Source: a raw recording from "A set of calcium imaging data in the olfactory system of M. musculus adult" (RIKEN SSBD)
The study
The authors use in vivo two-photon GCaMP imaging in adult mice at several stages of the olfactory system (sensory neuron cell bodies, their axon terminals in glomeruli, and mitral/tufted cells). They compare activity during nasal airflow and during odors.

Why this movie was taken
It is one trial of a series pairing benzaldehyde or valeraldehyde (1:100) with continuous or periodic airflow. Here it is benzaldehyde with continuous airflow (inferred from file labels); the odor itself may be pulsed. The signal is from mitral/tufted cells, probably dendrites in glomeruli (inferred); the GCaMP variant is not recorded. Both panels show the same 509 x 24 µm strip, 0.66 µm per pixel. Top: fluorescence (gray). Bottom: dF/F against the mean of 47-52 s: black no change, red +30%, yellow +80%, white +150% or more, blue -25%, cyan -50%. 207 frames, 0.106 s apart, each the mean of 3 scans, cover 47.0-68.8 s of a 76 s recording. Stimulus times are not recorded; onset at about 54 s is inferred from other trials. The 4 µm blur hides fine detail; motion and bleaching are uncorrected, and detector offset is not subtracted.

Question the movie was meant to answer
Does mitral/tufted cell calcium change around the odor period under continuous airflow and, if so, where, when and in which direction?

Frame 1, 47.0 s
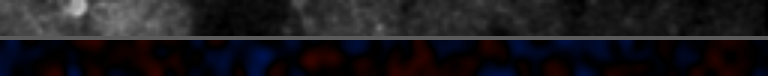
Mitral and tufted cells are the output neurons of the olfactory bulb. Each typically sends one apical dendrite into a single glomerulus, where axons of sensory neurons sharing one odorant receptor release glutamate onto it. Periglomerular, short-axon and granule cells inhibit these output neurons, so an odor can raise their firing in some glomeruli and lower it in others. GCaMP reports the resulting calcium: entry through glutamate receptors and voltage-gated channels brightens it, while a drop below tonic activity dims it. Airflow matters because, in other work, some sensory neurons also respond to mechanical pressure, so continuous flow may set the background on which benzaldehyde acts.

The network appears to be at baseline, about 7 s before the inferred odor onset. Resting GCaMP fills a brighter territory roughly 125 µm long, plausibly dendritic tuft of one or two glomeruli, with a compact spot about 12 µm across that could be a tufted cell body. A dark gap of some 65 µm, perhaps a vessel or unlabelled tissue, separates it from dimmer neuropil. Weak rises and falls in dF/F are scattered through both territories and the gap without following their borders, so they are probably mostly noise rather than coordinated firing.

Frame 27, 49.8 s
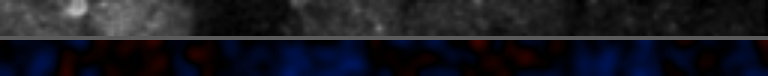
The mitral/tufted network is still in its pre-odor period, but it isn't quiet: glomerulus-sized patches of dendrite gain and lose calcium together, mostly within about 10% of their mean. A patch about 75 µm long beside the dark gap rises at 47.7 s, falls at 48.4 s, recovers weakly at 48.8 s and is about 10% low by 49.3 s. Another, farther from the gap, rises at 47.3 s, falls at 48.2-48.4 s and rises at 48.8 s. The brightest territory and the presumed cell body stay nearly flat, which argues against tissue motion or a laser change.

The clearest event lies inside the gap itself, where a sharply bordered block about 45 µm long gains about 15% at 48.9 s while the first patch is already fading. Scattered light should follow its source, so the gap probably holds dimly labelled dendrites of another glomerulus rather than only a vessel.

I would therefore revise the earlier reading of mostly noise. Dendrites within a glomerulus share sensory input and are electrically coupled in other work, so spontaneous or breathing- and airflow-driven bursts could synchronize them. No lasting change has begun, so any odor effect must stand out from these brief swings.

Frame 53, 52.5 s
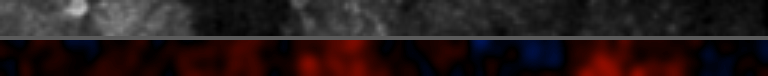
The mitral/tufted network remains in its pre-odor period, and its spontaneous activity now divides into at least three neighbouring units, probably separate glomeruli. Dendrites beside the dark gap gain about 10% at 50.2 s, fall to about -8% by 50.7 s, and gain 10-15% again around 51.5 and 52.4 s. The next patch, about 105 µm long, is slightly low at 50.2-50.7 s, rises to about +12% in its far half at 52.0 s and is mixed by 52.5 s. A third, beyond it, rises briefly by 5-10% at 50.1, 51.9 and 52.5 s.

Each patch changes as a block with its own timing, which fits dendrites sharing one glomerulus's input. The first patch's bursts come at uneven intervals of about 1.0-1.4 s and bear no consistent relation to those of the other patches, so neither breathing nor airflow is imposing a clear common beat; separate spontaneous drive, or inhibition between glomeruli, fits better. The presumed cell body and brightest dendrites change little, arguing against whole-field motion. The 52.5 s rises are not clearly larger than earlier bursts, so they don't yet indicate an odor response.

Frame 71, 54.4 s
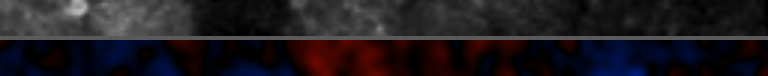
Mitral/tufted dendrites in neighbouring patches part ways here, but none has begun an unmistakable odor response. Beside the dark gap, they drop from their 52.5 s rise to slightly below their mean by 52.8 s, then fire two short bursts: about +8% at 53.1 s and about +14% at 53.6-53.7 s, as large as any so far. Each is gone within about 0.2 s, and by 54.4 s the patch has only begun to rise again, to about +7%. The third patch instead loses its 52.5 s rise over about half a second, falls below its mean by 53.4 s and is still slightly low at 54.4 s, apart from a mixed moment at 54.1 s.

The differing timing still fits separate glomerular inputs. The third patch's fall probably reflects a burst ending, perhaps followed by inhibition; because it starts before the inferred 54 s onset, odor suppression is unlikely to have caused it. The first patch's bursts now come about 0.5-0.7 s apart, quicker than before, but two intervals don't make a rhythm, and the other units don't share them. The 54.4 s rise is smaller than the earlier bursts.

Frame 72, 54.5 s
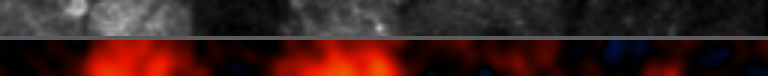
Mitral/tufted dendrites on both sides of the dark gap gain calcium together within one 0.1 s step, the first good candidate for a benzaldehyde response. In the brightest territory, nearly flat in the earlier bursts, the 70 µm or so next to the gap goes from slightly below its mean to roughly +25%, less at the gap border. The patch across the gap climbs from about +7% to +25%, locally over +40%, beyond the roughly +15% of its largest earlier burst. The second patch rises only weakly and the third stays mixed.

The presumed cell body and the dendrites beyond it barely change, so the brightest territory probably holds two glomeruli, only one of them recruited. That selectivity, with the middle of the gap also flat, argues against a laser change or simple whole-field movement. So fast a rise suggests synchronized sensory input driving many dendrites at once, and it fits the inferred 54 s onset. A strong breathing- or airflow-driven burst remains possible until the rise persists or recurs.

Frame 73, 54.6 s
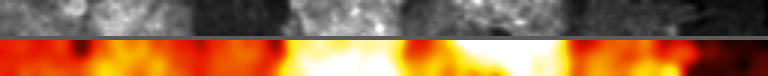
The mitral/tufted network now enters a strong, widespread calcium response, probably the benzaldehyde response that began at 54.5 s. Within about 0.1 s, dendrites beside the dark gap go from about +25% to +135%, locally past the +150% ceiling of the display. The second patch leaps from a weak rise to +130-150% in its far half, while its margin facing the first patch reaches only about +50%, perhaps marking a border between glomeruli. The third patch goes from mixed to about +50%. The block between the presumed cell body and the gap reaches about +60%, and the dendrites beyond the cell body now rise about 35%, so they may have been late rather than unrecruited. No region falls below its mean, so inhibition is not yet visible.

A synchronized sensory volley, perhaps at one inhalation or odor pulse, could depolarize many dendrites and trigger spikes that admit calcium. The staggered start suggests inputs differing in sensitivity. The far end barely changes, arguging against a laser change. The gap gains about 40%, strongest in its middle and weaker toward both borders, which fits responsive dendrites of its own better than light spilling from its neighbours.

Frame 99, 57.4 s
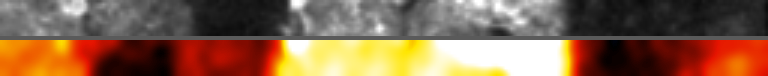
The mitral/tufted response becomes a train of regular pulses and narrows from nearly the whole strip to a few units, probably those whose receptors respond best to benzaldehyde. The first two patches peak together at 54.7, 55.5, 56.0, 56.6 and 57.3 s, about 0.6 s apart, each time reaching or nearing the +150% display ceiling; between peaks the first falls to roughly +55-65%. The first volley is about as large as any later one. Dendrites beyond the presumed cell body beat with them between about +30% and +60%, and the far end follows roughly 0.15 s later. No such beat preceded the odor, so discrete odor pulses probably pace the sensory volleys; breathing alone would be expected to show earlier.

Elsewhere the response is brief. By 55.0 s calcium is raised everywhere, including the far end (about +80-90%) and the gap (over +110% as a block of its own). The third patch loses most of its rise by 55.6 s and the gap by about 56.3 s. Dendrites between the presumed cell body and the gap follow no clear beat but decline almost smoothly from about +75% to near baseline by 57.4 s. Inhibition between glomeruli or adapting sensory input could end these responses, but no region clearly drops below its mean. The still-beating dendrites beyond the cell body support two units in that territory.

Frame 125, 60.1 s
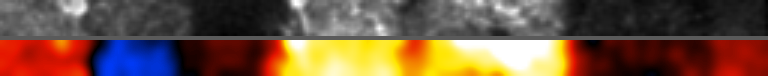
The mitral/tufted network now shows suppression alongside excitation. Dendrites between the presumed cell body and the gap cross below their pre-odor mean at about 58.0 s, then sink steadily, reaching about -18% by 60.1 s; a strip at the gap border lags and is only now near its mean. This block, among the first to be excited at 54.5 s, probably loses its tonic firing to inhibition from periglomerular or short-axon cells recruited by active glomeruli. Sensory neurons that are strongly driven and then adapt, or reduced sensory input in general, could do the same. In other work, stronger excitation across mitral/tufted glomeruli goes with stronger suppression in a subset of them [PMC11908152]. Its sharp borders, and neighbours beyond the cell body still pulsing between about +30% and +60%, argue against bleaching and further support two units there.

The first two patches keep the 0.6 s beat, with peaks at 57.8, 58.4, 59.1 and 59.6 s and the first falling to roughly +55-65% between them; at 60.1 s both are rising again. So steady a beat fits pulsed odor drive better than irregular breathing. The suppressed block does not deepen at these peaks, so its low calcium probably reflects slower, accumulated inhibition or lasting loss of drive. The third patch remains near baseline.

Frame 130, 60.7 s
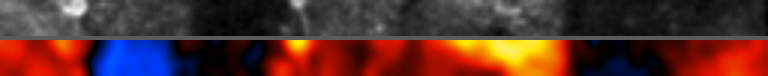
The two strongly driven mitral/tufted units give one more pulse and then lose most of their calcium within about half a second. Both peak near 60.2 s at about +130-150%, the tenth pulse since 54.7 s. The first patch drops to roughly +10-30% by 60.7 s, already below the troughs between earlier pulses, while the second declines about 0.1 s later and unevenly, its far half holding near +60-80%. A compact, soma-like spot with a thin process at the first patch's gap edge also stays high, perhaps a tufted cell clearing calcium more slowly.

At the 0.6 s beat, calcium should be climbing again by now toward a peak near 60.8 s. The continuing fall in the first patch therefore suggests that the odor train has stopped, though a single late or missed pulse remains possible. Whole-field dimming is unlikely because the far end, which pulses slightly later than the others, has just risen to about +30%.

The suppressed block stays near -20 to -25% although its active neighbours fade, favouring slow inhibition or lost tonic input over inhibition tracking their activity moment by moment.

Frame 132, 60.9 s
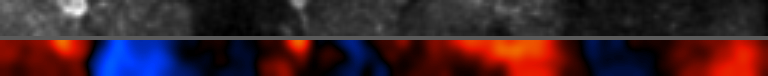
The two strongly driven mitral/tufted units keep losing calcium and miss a beat: on the 0.6 s rhythm an eleventh peak was due near 60.8 s, but none comes. Their pulsed drive has therefore probably ended, and the remaining calcium is being cleared. Most of the first patch reaches its pre-odor mean by 60.8 s, and part of it is slightly below by 60.9 s. That dip need not be inhibition: the reference period contained spontaneous bursts, so merely silent dendrites could read below it. The far half of the second patch drops from about +65% to +30% in 0.2 s, suggesting a slightly later and slower decay rather than sustained input.

The soma-like spot falls to roughly +45%, a proportional loss similar to the second patch's, which weakens my earlier suggestion that it clears calcium unusually slowly.

Dendrites beyond the presumed cell body also fade, to about +15%, while the far end stays near +25% and the suppressed block near -23%. These different courses argue against whole-field dimming. Odor offset is now the simplest reading, though the movie carries no record of the stimulus.

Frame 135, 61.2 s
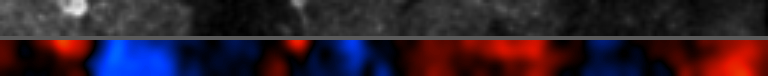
The first strongly driven unit sinks to the bottom of its pre-odor range, while the second keeps clearing calcium. By 61.0 s most of the first patch lies below its pre-odor mean, averaging about -5% and locally -10 to -15%. Its troughs before the odor were at least as deep on average, about -10% at 49.3 s, so lost spontaneous activity explains this without any added inhibition. The far half of the second patch slows its fall, from about +30% to +15-20% by 61.2 s, as expected if residual calcium is being removed without fresh input. The soma-like spot fades in parallel to about +30%.

About a second, more than one and a half beats, has passed without recovery since the 60.2 s peak. None of the earlier gaps between pulses exceeded about 0.7 s, so this is very probably odor offset.

Dendrites beyond the presumed cell body approach baseline, yet the suppressed block holds near -25%, so its loss of activity outlasts most neighbouring excitation. The far end stays near +25% but no longer pulses, perhaps a slower drive of its own.

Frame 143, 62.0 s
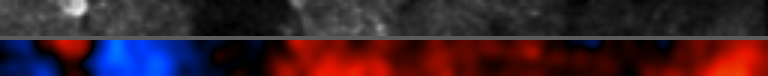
The first strongly driven unit becomes active again, but only weakly, so the network is probably returning to spontaneous or airflow-driven activity rather than resuming its odor response. Its dendrites go from about -5% at 61.2 s to roughly +15% by 61.5 s, dip at 61.7 s and reach about +20% at 62.0 s. These swings only slightly exceed the pre-odor bursts of 10-15% and fall far short of the odor pulses. That favours odor offset, although lingering odor could look similar. The quick recovery also argues against lasting inhibition of this unit.

The second patch lacks a comparable rebound and stays near +10-15%, as residual calcium clears. The third has its own burst, reaching +35-40% over a few tens of micrometres at 61.7 s and nearly gone by 62.0 s, consistent with separate glomerular input.

Dendrites beyond the presumed cell body slip slightly below their mean. The suppressed block stays near -25%, so its lost drive or inhibition persists while neighbours regain activity.

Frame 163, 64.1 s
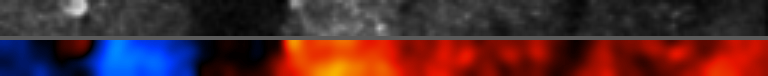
The first strongly driven mitral/tufted unit builds a sustained second phase of activity instead of returning to brief spontaneous swings. Its dendrites climb in small steps from about +20% to roughly +45%, locally over +60%, by 64.1 s, and the soma-like spot at its gap edge rises with them. This is about three times its pre-odor bursts, so my reading at 62.0 s of a return to spontaneous activity now looks too simple. The two-second climb is far slower than the 54.5 s onset, suggesting gradual summation of bursts, release from inhibition or lingering odor rather than another abrupt volley. The second patch rises only weakly. The third fires its own burst at 62.7 s, to about +35%, with smaller ones afterwards.

The suppressed block stays near -25 to -30% and its low calcium extends to the gap border, so lost drive or inhibition there outlasts the main response by over three seconds.

Within the gap, a sharply bordered block reaches about +25-30% at 62.3 s and is near baseline by 62.8 s, while the suppressed block stays low. It matches the separate burst seen there before the odor and again favours dim dendrites over out-of-focus light.

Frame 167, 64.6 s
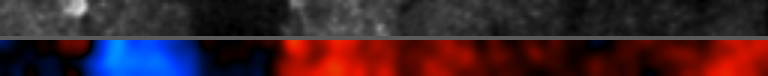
The first strongly driven mitral/tufted unit passes the crest of its second phase, and its calcium begins to drain. Its dendrites hold near +45% until about 64.3 s, then ease to roughly +25% by 64.6 s, and the soma-like spot at its gap edge fades with them. Reduced drive with ordinary calcium clearance is probably enough to explain this gradual fall. The unit remains well above its mean, so one half-second cannot tell a dip between bursts from the end of the phase.

The second and third patches also weaken, nearing baseline around their shared border by 64.5 s, while the far end holds near +25%. A partly shared input waning across neighbouring units fits better than whole-field dimming.

Dendrites beyond the presumed cell body recover from slightly below their mean to near baseline, yet the suppressed block stays near -30%. Its persistent low calcium therefore looks specific to that unit, through local inhibition or lost tonic input, rather than a spreading bulb-wide effect.

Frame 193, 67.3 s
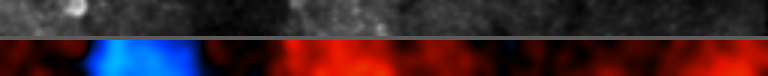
The first strongly driven mitral/tufted unit stays active, so its second phase did not end at 64.6 s. Its dendrites climb from about +25% to +40% by 65.6 s, ease to about +30%, return to just over +40% at 66.9 s and drop to about +25% at 67.3 s. I was therefore wrong to call 64.2 s the crest: the fall that followed was a dip. Recurrent bursts on raised calcium, a little over a second apart like many of its pre-odor bursts, fit renewed spontaneous or airflow-driven input, lingering odor or heightened excitability after the odor. The latest drop could be another dip.

The second patch remains only weakly raised, while the third fires bursts of about +35% at 66.1 s and +30% at 67.0 s with no fixed relation to the first, suggesting that the units are again driven largely independently.

The suppressed block shows no recovery and deepens slightly, to about -35%, and to -40% in its part nearest the presumed cell body. More than six seconds after the main response, sustained loss of tonic input or long-lasting inhibition fits better than brief synaptic inhibition. The tissue keeps its lateral alignment, so sideways drift is not the cause, though a slow focus change could contribute.

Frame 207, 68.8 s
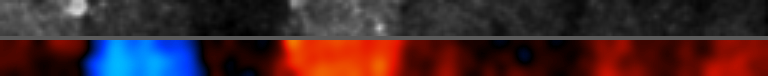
The first strongly driven mitral/tufted unit bursts again, confirming that its 67.3 s drop was another dip. Its dendrites climb over about a second from roughly +25% to +40-45% by 68.6 s, with the soma-like spot rising too, then ease slightly by 68.8 s. Such slow climbs fit recurrent input or heightened excitability better than a fresh synchronized odor volley. The second patch gains about +15% at 68.3 s and has lost most of it by 68.6 s while the first stays high, consistent with separate, perhaps spontaneous, drive.

The suppressed block remains near -35 to -40% over ten seconds after falling below its mean, with stable borders and the presumed cell body unmoved. In a companion trial labelled benzaldehyde with continuous airflow, the same block is excited, crosses below its mean at the same time and ends near -40%, so chance focus drift or bleaching is an unlikely cause. Prolonged loss of tonic sensory or airflow-driven input, or sustained inhibition, remain the candidates.

This trial therefore shows broad early excitation, pulsed drive of a few units, then opposite lasting changes in different units. Their link to benzaldehyde gains from that repeat but still rests on an inferred onset and file labels.

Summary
Mitral and tufted cells collect odor input from sensory axons in glomeruli, while local interneurons restrain them; GCaMP reports the resulting calcium. From 47 to 54.4 s, neighbouring dendritic units, probably separate glomeruli, showed brief, largely independent bursts of about 10-15%. At 54.5 s dendrites on both sides of the dark gap gained calcium together, and by 55.0 s the whole strip was active, including a block inside the gap, as expected from a synchronized sensory volley. The response then became a train of ten pulses 0.6 s apart, peaking from 54.7 to 60.2 s. Two units beyond the gap swung most strongly, often to the +150% display ceiling; dendrites beyond the presumed cell body and, slightly later, the far end followed the same beat. The third patch responded only briefly. No eleventh pulse came, and most of the strong units' calcium was gone by about 61 s, probably because odor drive had ended.

The block between the presumed cell body and the gap reversed: among the first excited, it declined almost without pulses, was near baseline by 57.4 s, below its pre-odor mean from 58.0 s, and at about -35 to -40% at 68.8 s. The first strong unit returned to the bottom of its pre-odor range near 61 s, then built a weaker second phase, about +45% at 64.1 s, and remained active to the end.

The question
Yes for this movie, with the cause less certain. Mitral/tufted calcium clearly changes at the inferred odor period. The 47.0 s frame shows only weak fluctuations; 54.5 s shows abrupt excitation on both sides of the gap. At 60.7 s the strong units are fading unevenly while the block between the presumed cell body and gap is suppressed. The 62.0 and 68.8 s frames show that suppression persisting while the first unit regains activity. Direction therefore depends on both unit and time. A companion trial with the same labels repeats the pulses, the reversal and the second phase. The 0.6 s beat is absent before and after the odor here, whereas in a benzaldehyde trial labelled periodic airflow the units beat at 0.6 s without odor too. So under continuous flow the beat probably comes from pulsed odor rather than airflow or breathing. Without recorded stimulus times or an odor-free trial, none of this can be attributed to benzaldehyde with certainty, and absolute sizes are uncertain because the detector offset was not subtracted.

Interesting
1. One unit switches from excitation to suppression lasting over ten seconds. Accumulated interneuron inhibition, or strongly driven sensory neurons that adapt and lose their tonic drive, could explain it. In other work, mitral/tufted glomeruli excited by an odor are often suppressed for seconds after it ends [PMC13066794], but here suppression begins while odor pulses continue. I am confident of the reversal, which repeats in the companion trial; in two valeraldehyde trials labelled continuous airflow the same block is excited only briefly, dips by about 12% and recovers soon after offset. The cause is open. Imaging sensory terminals and mitral/tufted dendrites together, with local GABA-receptor block, would help separate these.

2. The first unit's slow second phase follows its return to low calcium around 61 s. It could reflect lingering odor, release from inhibition or renewed airflow drive. It recurs in the companion trial but not in the benzaldehyde trial labelled periodic airflow, nor in the valeraldehyde trials, where this unit ends below its mean or near it. That hints at an interaction of odor and airflow, from few trials. Record odor concentration and vary odor duration and airflow.

3. Units that burst independently before the response are locked to one 0.6 s beat during it, then separate again. Pulsed odor imposes shared drive on otherwise distinct glomeruli, while the block that becomes suppressed hardly follows it. I am confident of the locking, less of what paces it. Recording the odor valve and respiration would settle that.

